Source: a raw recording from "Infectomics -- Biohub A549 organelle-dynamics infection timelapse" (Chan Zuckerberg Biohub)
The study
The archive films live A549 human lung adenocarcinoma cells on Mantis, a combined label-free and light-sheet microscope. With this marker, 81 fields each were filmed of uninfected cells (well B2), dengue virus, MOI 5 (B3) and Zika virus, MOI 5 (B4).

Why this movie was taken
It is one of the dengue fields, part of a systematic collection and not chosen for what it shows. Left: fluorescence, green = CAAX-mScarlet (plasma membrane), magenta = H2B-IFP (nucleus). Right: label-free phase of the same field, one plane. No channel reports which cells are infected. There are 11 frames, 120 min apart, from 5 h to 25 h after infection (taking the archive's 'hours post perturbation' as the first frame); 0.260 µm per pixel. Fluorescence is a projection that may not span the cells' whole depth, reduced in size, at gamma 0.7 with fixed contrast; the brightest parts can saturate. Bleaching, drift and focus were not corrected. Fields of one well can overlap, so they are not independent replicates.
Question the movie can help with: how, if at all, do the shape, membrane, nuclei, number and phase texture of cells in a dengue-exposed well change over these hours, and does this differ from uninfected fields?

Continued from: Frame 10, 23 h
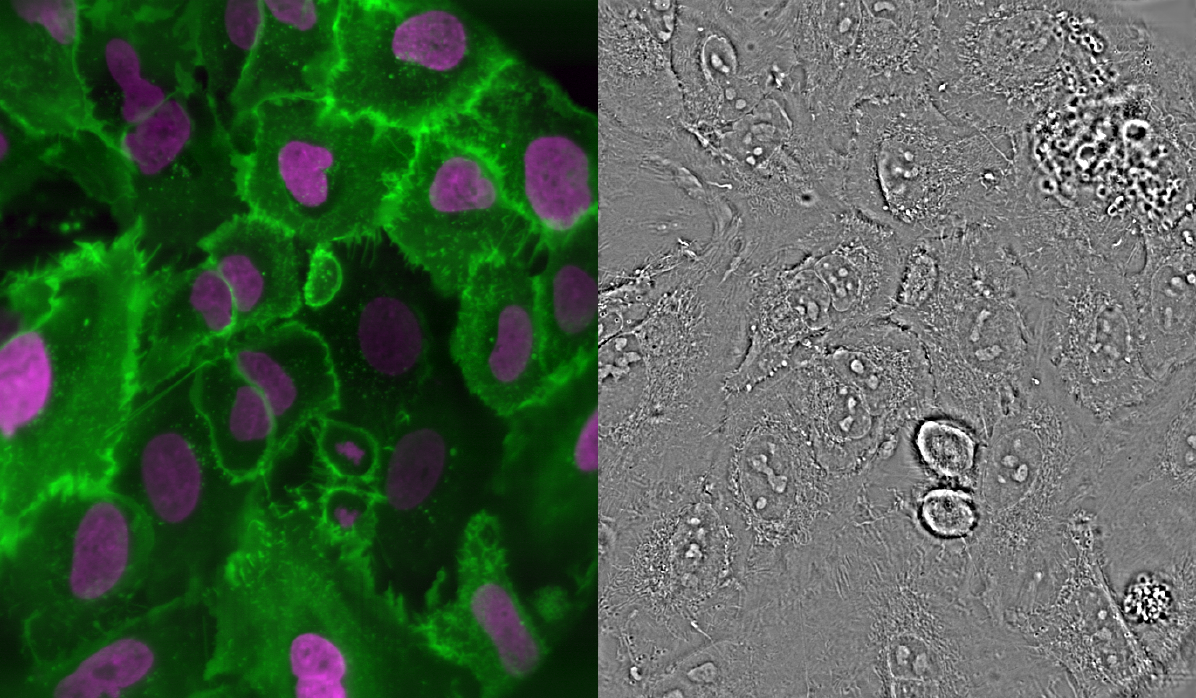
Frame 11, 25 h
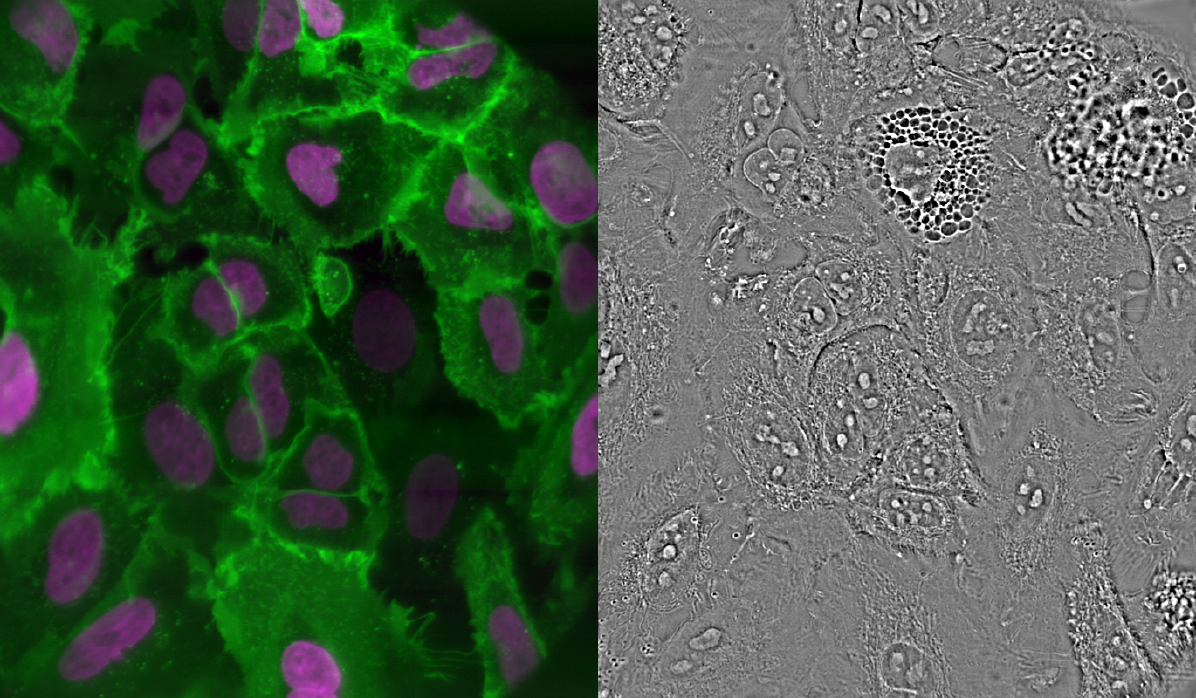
One cell has become massively vacuolated within two hours. At 23 h the cell with the notched nucleus had ordinary granular cytoplasm; now closely packed compartments, mostly 1–2.6 µm wide, ring its nucleus in phase. Its CAAX outline and H2B nucleus remain intact, so this is not blebbing or lysis. The compartments are dark where dense nucleoli are bright, so they are probably watery swollen ER or endosomes rather than lipid droplets, and they lack clear CAAX rims. Zika infection can swell the ER into such vacuoles (PMC6971992). Two cells of another dengue field look the same at 25 h, while no cell does in three uninfected fields or one Zika field. That suits a dengue effect, but one well and a simultaneous onset also suit a local culture stress.

A second flat cell beside the upper-right granule cluster has similar large compartments, absent at 23 h; the cluster itself still looks like debris.

Division continues: the rounded pair from 23 h has flattened into two cells with reformed nuclei and nucleoli, and at the top two lobed nuclei with a new CAAX boundary between them replace one. Most cells remain spread, so any cytopathic effect is confined to a few, with none proven infected.

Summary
A549 cells form an epithelial layer by crawling, adhering to neighbours and dividing. Between 5 and 15 h, cells around bare substrate extended ruffled CAAX-rich margins and closed the gap, probably with actin-driven protrusion. One early division probably failed at cytokinesis: two separate bright daughters at 7 h shared one outline by 9 h and stayed binucleate. Division was more frequent later, with at least six between 15 and 25 h. Most daughters respread with nucleoli restored.

A few cells followed other courses. A blebbed, probably apoptotic cell was present from 5 h and its remnant persisted for many hours. A punctate cell with a large vacuole stayed spread until 15 h, then contracted into refractile globules by 17 h and probably died; its own nucleus was no longer seen. By 25 h, the cell with the notched nucleus, and part of another near the field edge, had filled with compartments while keeping their membranes and nuclei. Dengue is known to replicate on ER membranes, but this movie cannot show whether that happened here.

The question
Cell shape, nuclei and number give no clear dengue effect. Most cells remained spread, with intact nuclei and visible nucleoli, through 25 h. Nuclei in view rose from about 19 to 30; three uninfected fields went from 15 to 35, 13 to 21 and 25 to 30, so the rise is ordinary, though migration and drift affect it. Mean CAAX signal fell by about 28%, against changes of −13 to +11% in the uninfected fields, but bleaching and loss of bright cells confound this. Divisions argue against a field-wide cycle block or widespread killing, although the dividing cells may be uninfected.

Phase texture is the candidate difference. The abrupt vacuolation at 25 h recurs in two cells of a second dengue field and was not seen in three uninfected fields or one Zika field. This is suggestive, but these are few fields from one well each, and no marker shows infection. The collapse at 17 h occurred in a cell already abnormal at 5 h and cannot be assigned to dengue.

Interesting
1. The notched-nucleus cell vacuolated between 23 and 25 h, as did cells in a second dengue field over the same interval. Its compartments, mostly 1–2.6 µm wide, look less dense than the cytoplasm, favouring swollen ER or endosomes over lipid droplets. The shared timing could reflect infection reaching a threshold or a well-wide stress. The vacuolation is certain; its origin and viral cause are not. Live ER and endosome markers, then dengue NS3 or dsRNA staining of the same cells, with mock wells handled identically, would separate these.

2. The first vacuolated cell's nucleus grew in projected area from about 100 to 275 µm² between 7 and 9 h as the cell flattened and the vacuole shifted. Mechanical compression may be reversible. I am confident in the shape change, less in its cause: the early H2B signal is saturated and the projection may miss depth. Unsaturated 3D nuclear volume and vacuole deflation could test it.

3. Four neighbouring cells divided within about eight hours after the gap closed. They may be related cells with similar cycle timing, but other cells divided elsewhere in the field and uninfected fields also gained nuclei, so chance is a strong rival. Lineage tracking with FUCCI across many fields, tested against shuffled positions and times, could decide.

